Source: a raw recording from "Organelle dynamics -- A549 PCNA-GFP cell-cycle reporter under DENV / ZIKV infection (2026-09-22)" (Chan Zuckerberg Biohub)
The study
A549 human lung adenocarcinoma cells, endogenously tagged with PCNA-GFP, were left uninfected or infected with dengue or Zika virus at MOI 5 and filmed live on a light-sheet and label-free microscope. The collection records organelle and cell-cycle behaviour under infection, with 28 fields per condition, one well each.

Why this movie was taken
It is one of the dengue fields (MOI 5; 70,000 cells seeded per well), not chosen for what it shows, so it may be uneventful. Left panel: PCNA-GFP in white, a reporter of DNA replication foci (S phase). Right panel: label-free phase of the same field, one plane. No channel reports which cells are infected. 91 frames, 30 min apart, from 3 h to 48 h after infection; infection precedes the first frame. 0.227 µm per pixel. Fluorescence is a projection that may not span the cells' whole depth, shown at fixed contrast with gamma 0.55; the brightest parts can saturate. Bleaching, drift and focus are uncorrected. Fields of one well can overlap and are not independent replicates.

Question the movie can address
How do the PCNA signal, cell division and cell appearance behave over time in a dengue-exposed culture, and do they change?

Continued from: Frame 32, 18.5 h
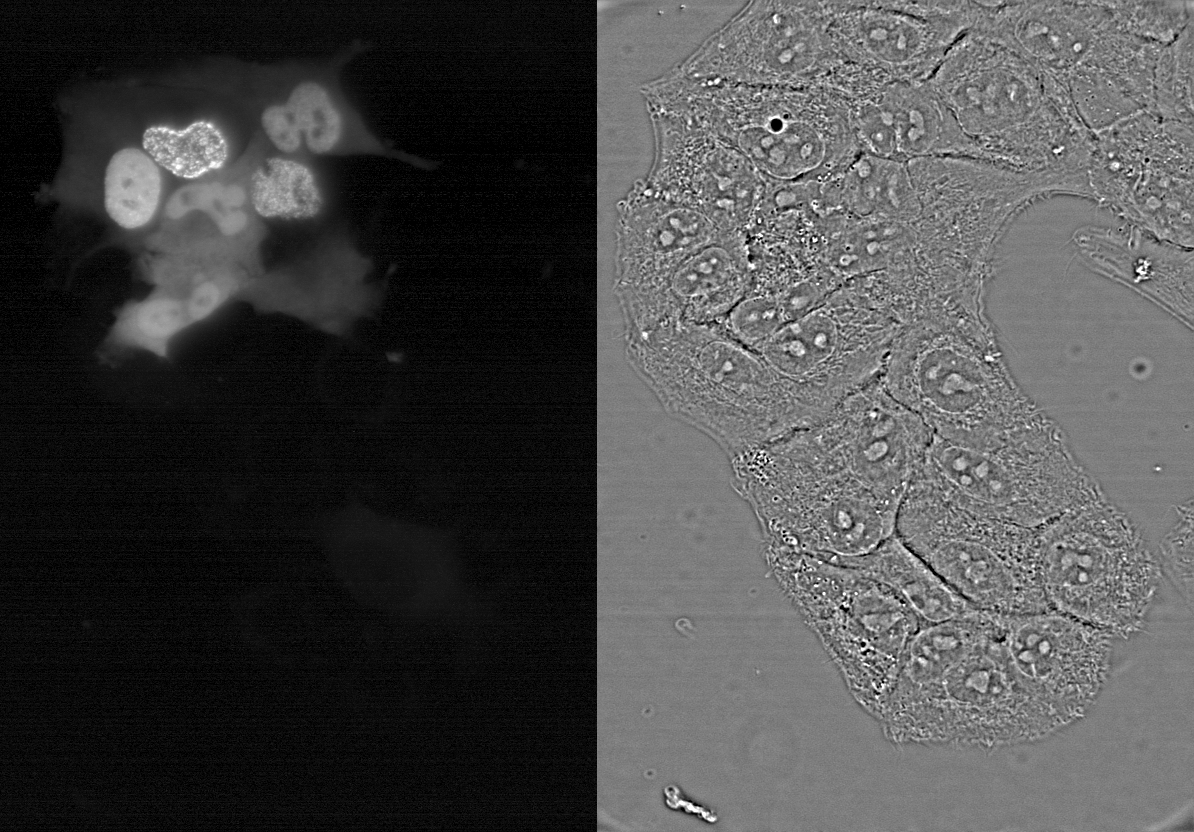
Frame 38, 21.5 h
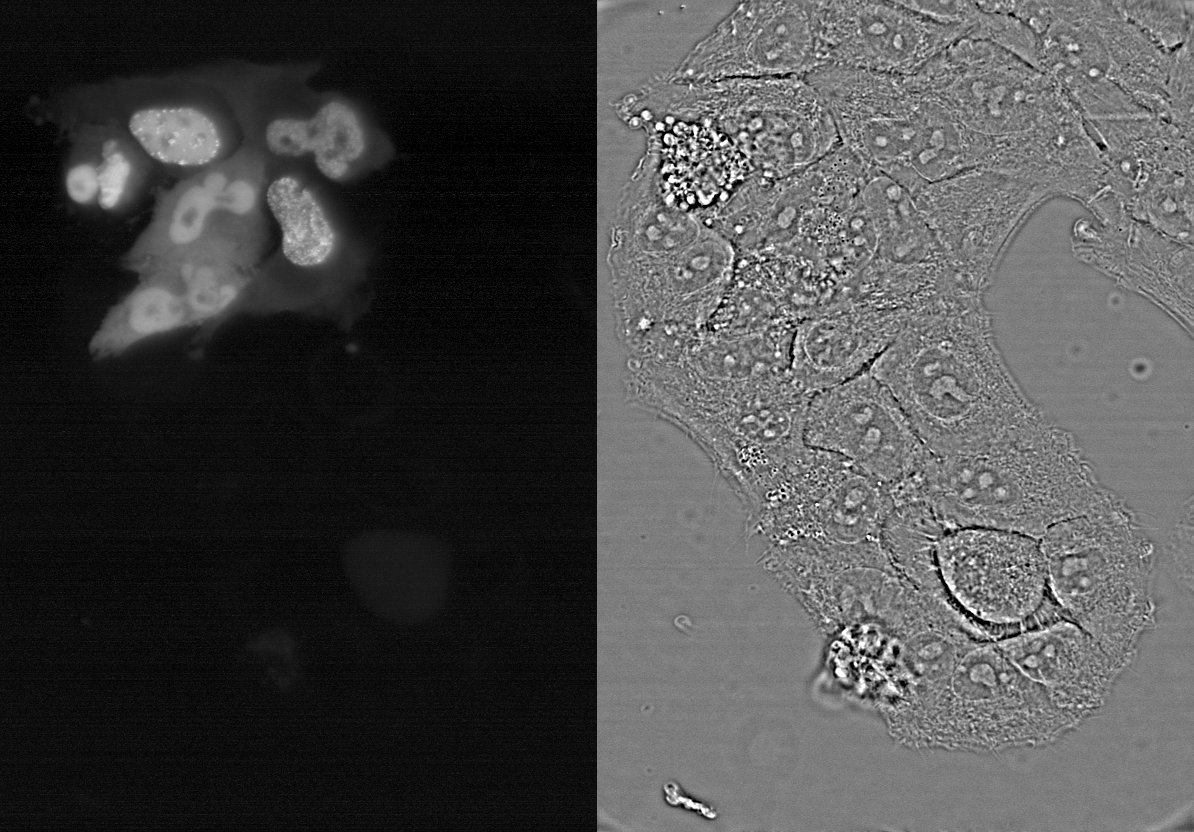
The culture has its first clear deaths, and they are abrupt. A weakly tagged cell in the lower island collapses into a blebbing, granular mass by 20.0 h. By 21.5 h the left-hand cell thought to be in G2 does the same: its nucleus, smooth and intact at 21.0 h, is now compact bright fragments. That fits apoptosis, with nuclear fragmentation, better than mitosis, which here dispersed PCNA and left a dark chromosome plate. Dengue, imaging stress or background death could each be the trigger.

Its upper neighbour nears the end of replication after about 14 h. Its foci coarsen from 20.0 h and mostly disappear by 21.5 h, leaving a few spots. The lower first-pair daughter keeps replicating; its bilobed sister stays without foci. The second pair's misshapen nuclei stand out more from cytoplasm, so import continues.

Weakly tagged cells still cycle: one rounds at 20.5 h and is replaced by flat cells, probably daughters, and another rounds at 21.5 h, probably entering mitosis.

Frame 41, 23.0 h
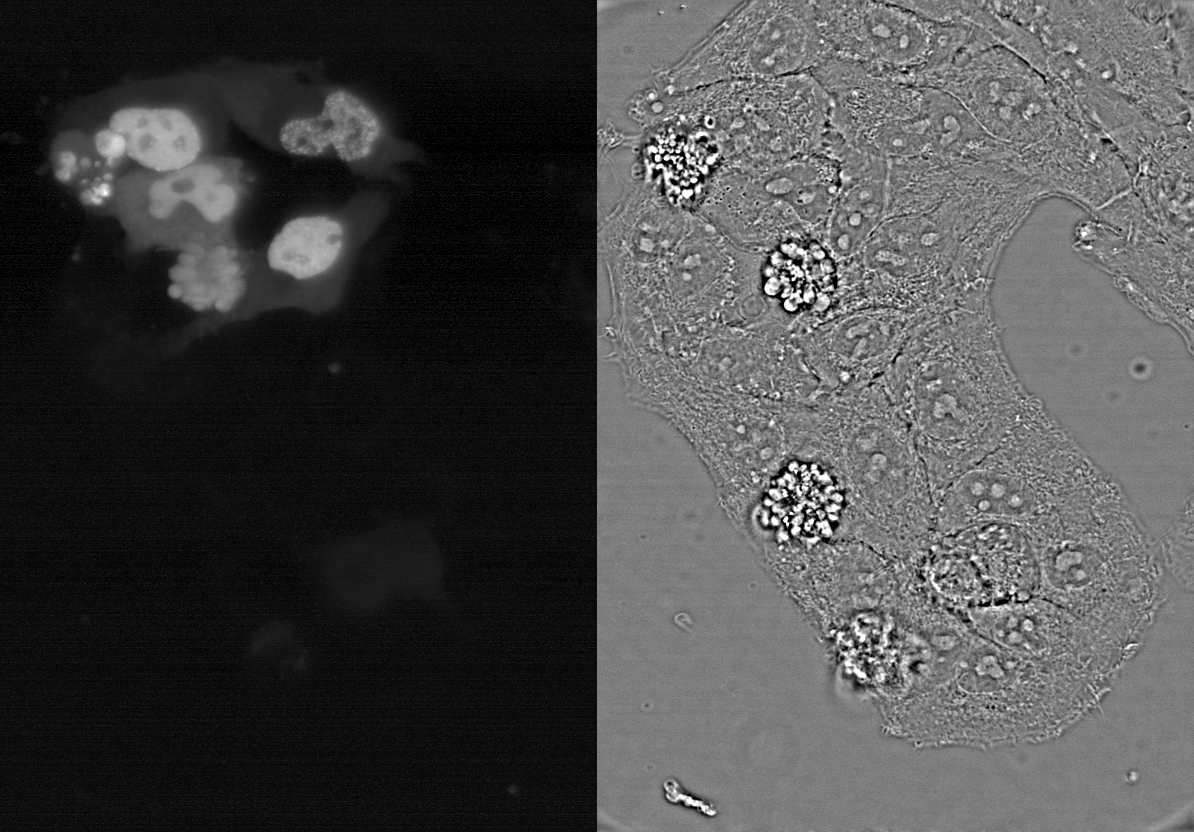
Two more cells die while others keep cycling. In the second pair's lagging daughter, PCNA spreads almost evenly between nucleus and cytoplasm by 22.5 h while the cell is still spread, and by 23.0 h the cell is a blebbed cluster. The nuclear barrier probably failed before collapse; mitosis also mixes PCNA, but blebbing without a chromosome plate favours apoptosis. A weakly tagged cell at the lower island's edge collapses by 22.5 h. Both had granular or vesicle-rich cytoplasm beforehand, perhaps marking stress. The deaths now cluster in time, but this film alone cannot attribute them to dengue.

The long-replicating upper cell loses its last foci, and the lower first-pair daughter loses its own between 22.0 and 22.5 h, after about 8 h; both probably enter G2. The bilobed sister regains distinct foci, so its earlier loss was probably an interruption; faint mottling at 21.5 h suggests resumption had already begun. The rounded weakly tagged cell forms two bodies at 22.5 h that are flattening by 23.0 h, consistent with division.

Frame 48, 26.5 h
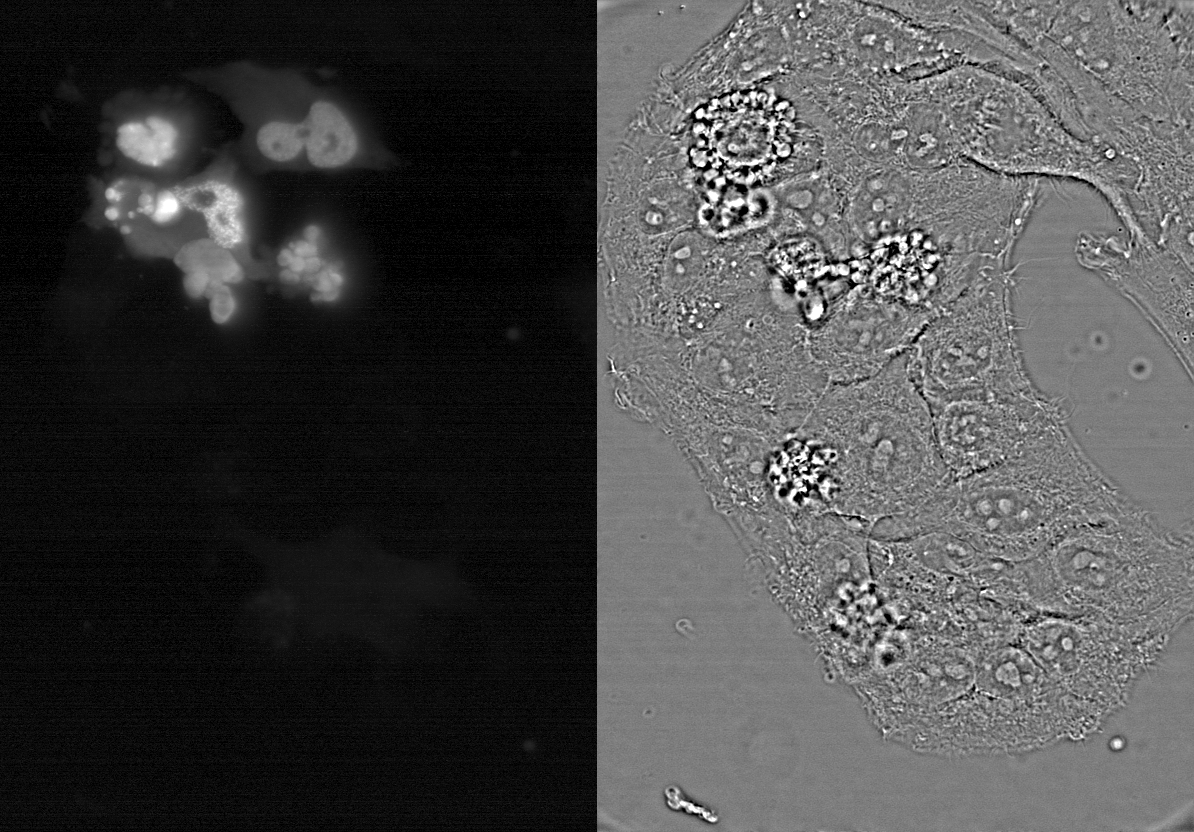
Two tagged cells thought to be in G2 die without visible mitosis. The lower first-pair daughter's nucleus wrinkles by 25.5 h, becomes deeply indented by 26.0 h and is a cluster of PCNA-containing blebs by 26.5 h. The long-replicating upper cell abruptly gains scattered bright PCNA spots at 26.0 h, perhaps from DNA damage or early chromatin collapse. By 26.5 h its nucleus is shrunken, with PCNA still inside a blebbing cell; that fits apoptosis, since mitosis would release it. Counting the earlier left-hand cell, three cells have died about 3.5 to 4.5 h after losing foci. The first two reached mitosis in about 1.5 h, but tagged cells in uninfected fields of this experiment take about 2 to 4.5 h, so these deaths fall within an ordinary G2 and no delay is shown. Dengue cannot be singled out.

The second pair's surviving daughter gains foci at 25.0 h, about 15.5 h after division. The bilobed cell loses its foci again by 24.5 h, perhaps finishing replication.

A weakly tagged cell rounds up with a probable metaphase plate at 25.5 h; two nucleated daughters lie there by 26.5 h, so division continues alongside death.

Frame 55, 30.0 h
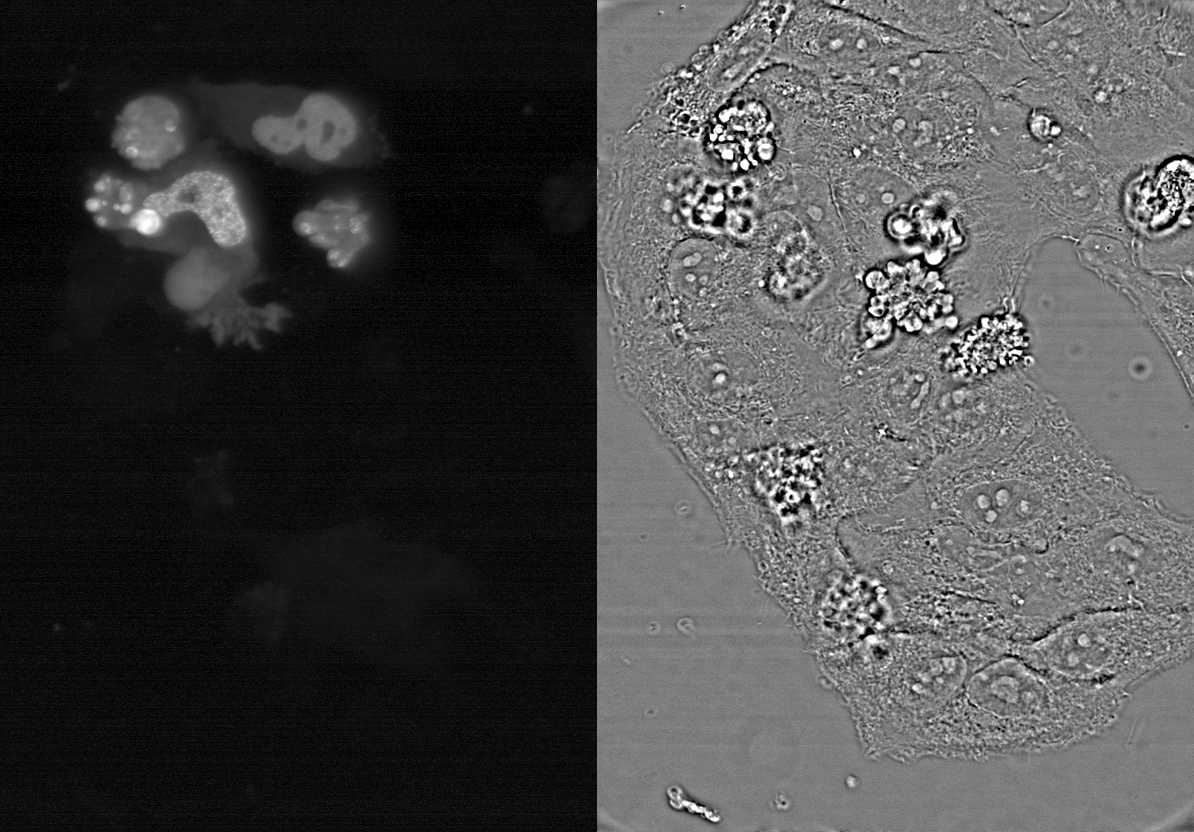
Death continues among weakly tagged cells, while only two tagged nuclei still look intact. One weakly tagged cell at the right-hand side collapses into blebs by 27.0 h and has not respread by 30.0 h, so death is likelier than division. Two more, beside the free space, blister at 29.5 and 30.0 h. Division has not stopped: a weakly tagged cell next to an older corpse rounds up at 28.0 h with a probable chromosome plate, two flat cells share its place at 28.5 h, and each has a nucleus by 29.5 h.

Cells already dying keep breaking down. In the upper one, PCNA held in nuclear lumps at 26.5 h spreads through the rounded body by 27.5 h, so the nuclear barrier has probably failed. The lagging daughter's blebbed remnant becomes a smooth oval by 27.0 h, suggesting swelling, yet it retains PCNA, so its membrane is probably not fully open.

The second pair's surviving daughter is still replicating, with dense foci. The bilobed cell remains smooth and undivided 5.5 h after losing its foci, compatible with G2 delay, though death has not followed on the earlier timetable. The rising deaths could be viral, but this film alone cannot show it.

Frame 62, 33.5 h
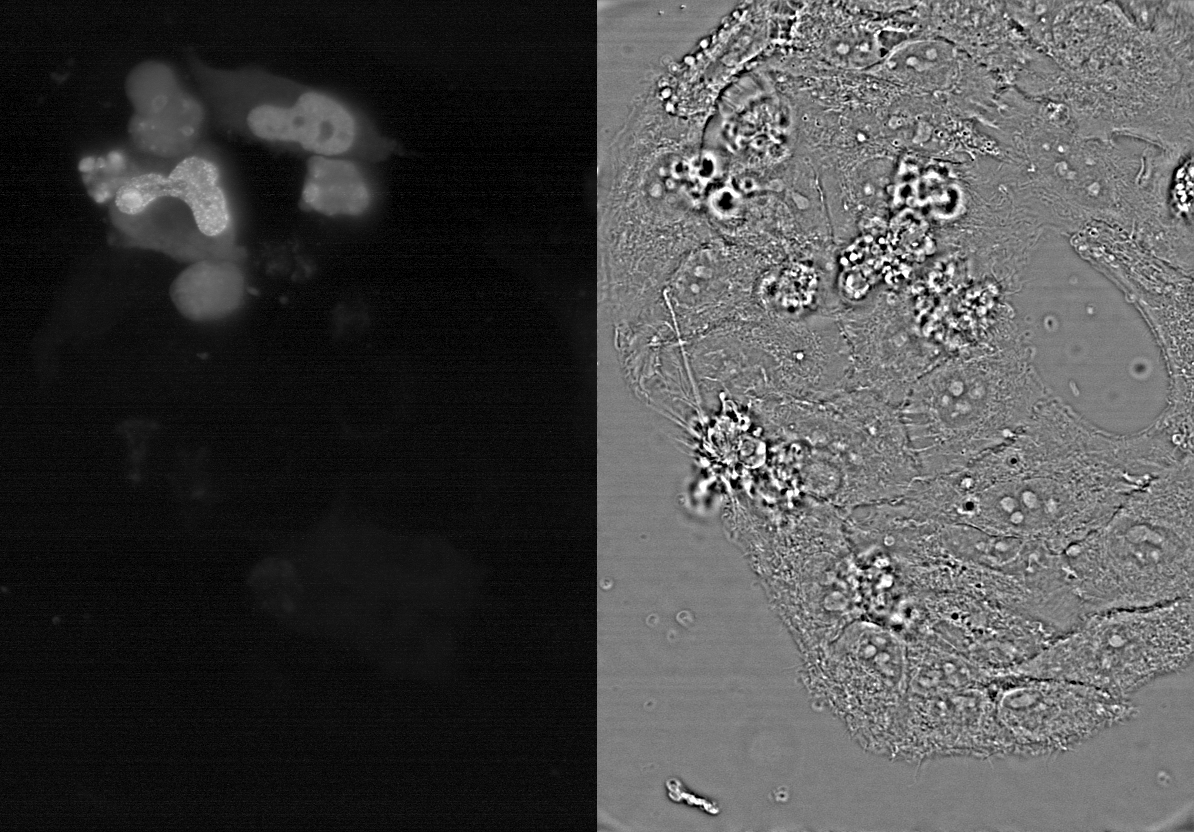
Division and death still run side by side in the exposed culture. At the lower tip, two neighbouring weakly tagged cells divide about half an hour apart. One thickens into a spindle at 31.5 h and is two bodies by 32.0 h. The other is round at 32.0 h with a probable chromosome plate across it and becomes two bodies by 32.5 h; spread cells with nucleolated nuclei fill the tip by 33.5 h, where two lay before. In contrast, a cell at the left edge collapses by 33.0 h beside an older corpse and leaves taut retraction fibres without respreading, so death is likelier. The two blistered cells beside the free space have not recovered.

Older corpses keep degrading: the upper one balloons a smooth blister from 32.0 h, suggesting late swelling, but it retains PCNA. A bright fragment against the replicating nucleus dims sharply by 33.5 h, perhaps by rupture or digestion.

The second pair's survivor still replicates after at least 8.5 h. The bilobed cell remains smooth and undivided 9 h after losing its foci, strengthening the case for G2 delay, although completion of its DNA is unproven.

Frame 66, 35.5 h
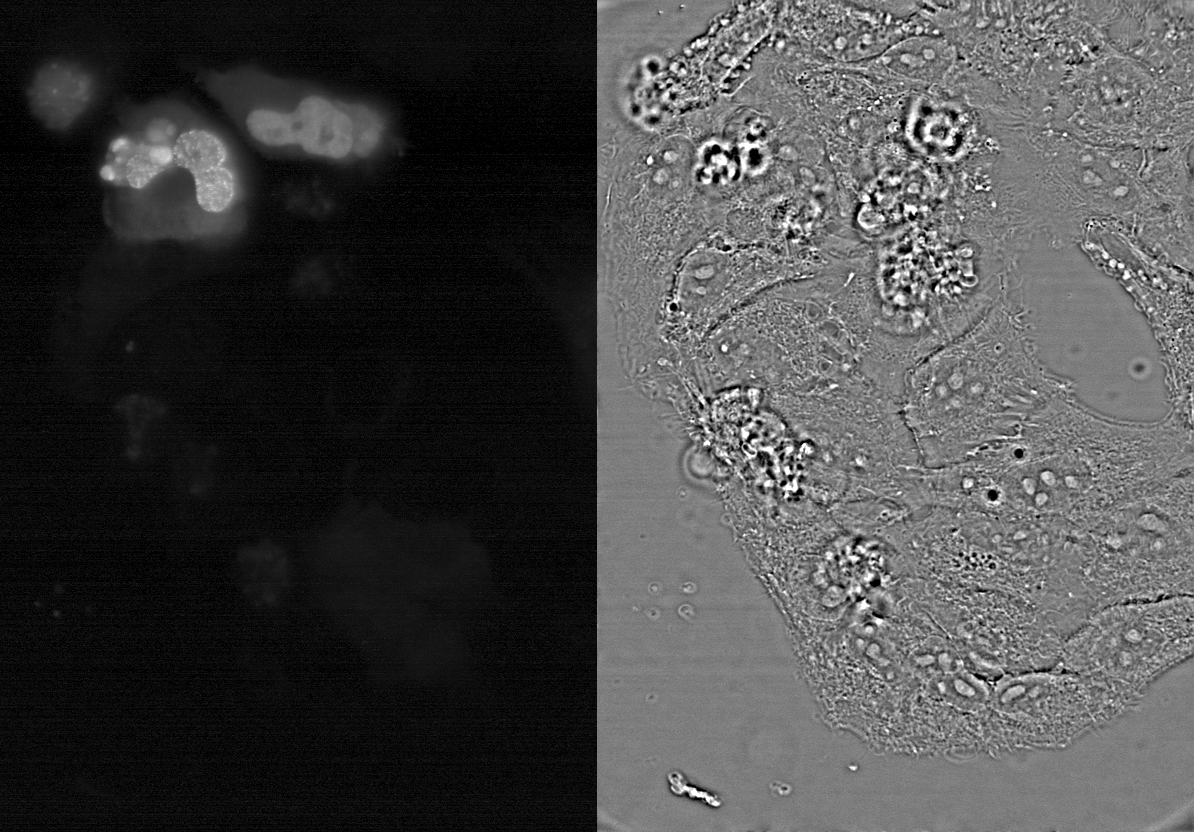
Membranes of older corpses now seem to fail while surviving cells keep cycling. The upper corpse's balloon dims at 34.5 h and is gone by 35.0 h, and the smooth oval remnant loses its PCNA between 34.5 and 35.0 h while debris persists in phase. That fits late rupture releasing soluble PCNA, though burial or detachment could contribute. The upper corpse then shifts to the sheet's edge, suggesting weak attachment.

The bright fragment beside the replicating nucleus is bright again at 34.0 h, so its earlier dimming was probably movement through depth, not digestion.

That nucleus keeps dense foci at least 10.5 h after S-phase entry, but by 35.5 h its curved bar is pinched into lobes. With foci retained, this is deformation, not mitosis; early nuclear breakup is possible. The bilobed cell is still smooth and undivided.

At the upper right, a weakly tagged cell is round with retraction fibres at 34.0 h and flat cells lie there by 34.5 h, probably daughters. The collapsed left-edge cell has not respread, supporting death. No new death is clear.

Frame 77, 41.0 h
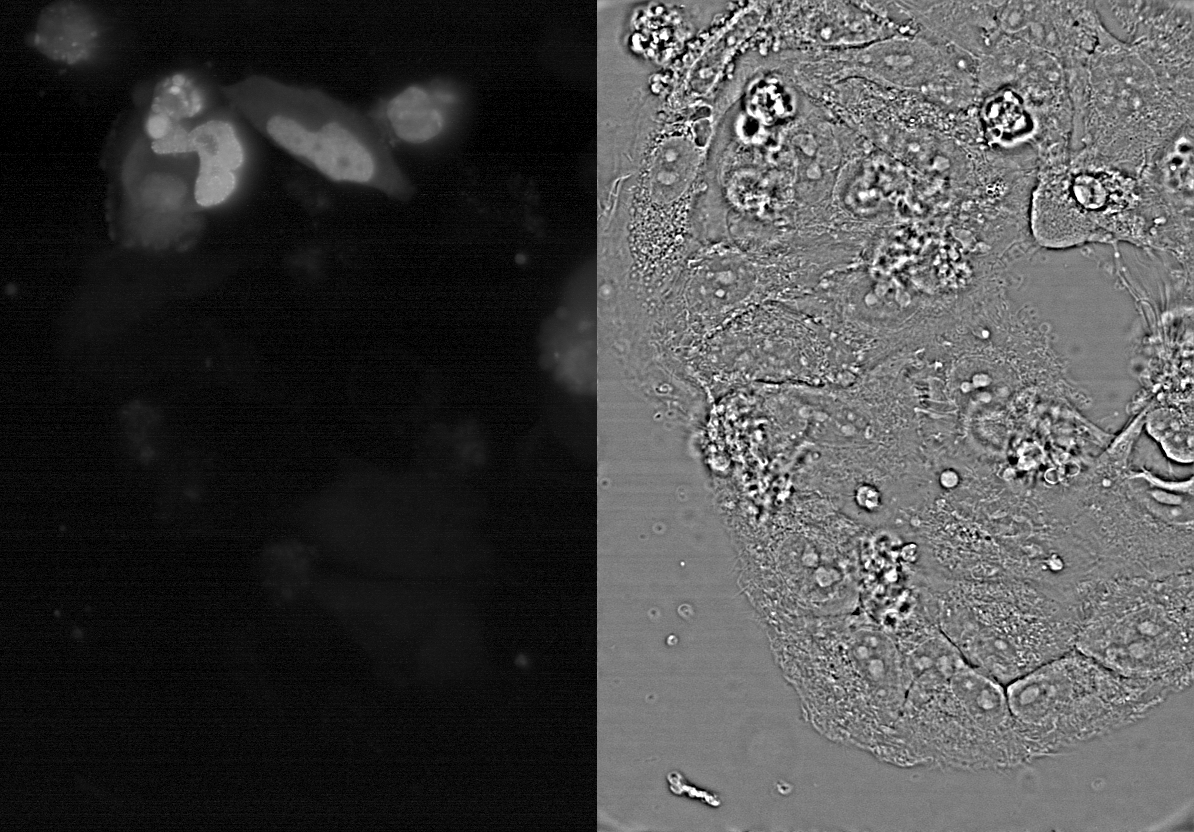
The last tagged cell known to be replicating finishes its visible DNA synthesis but does not go on to divide. The second pair's survivor still has foci at 36.5 h; they fade at 37.0 h, and its PCNA is smooth around nucleoli by 37.5 h, about 12.5 h after S-phase entry. It probably enters G2, although stalled replication could also remove foci. Its pinched bar reopens as a smooth curve and indents again by 41.0 h, so the earlier idea of early nuclear breakup loses support. Its dead sister's granular remnant, now only faintly PCNA-positive, lies against it. The bilobed cell still has an intact nucleus about 16.5 h after losing its foci and extends a protrusion by 39.0 h: it is arrested or delayed, but alive.

Other cells keep dying. A weakly tagged cell bordering the free space shrinks onto its retraction fibres from 37.5 h and balloons a smooth blister from 39.5 h, probably dying by swelling rather than by many small blebs. Another beside the free space is spread at 38.0 h, collapses into blebs by 38.5 h and has not respread. A brightly tagged body, not followed before, enters at the right edge at 37.0 h and stays a granular, PCNA-containing mass, also favouring death. No completed division is clear. Cycling may be slowing as death continues, but dengue's role remains unproven.

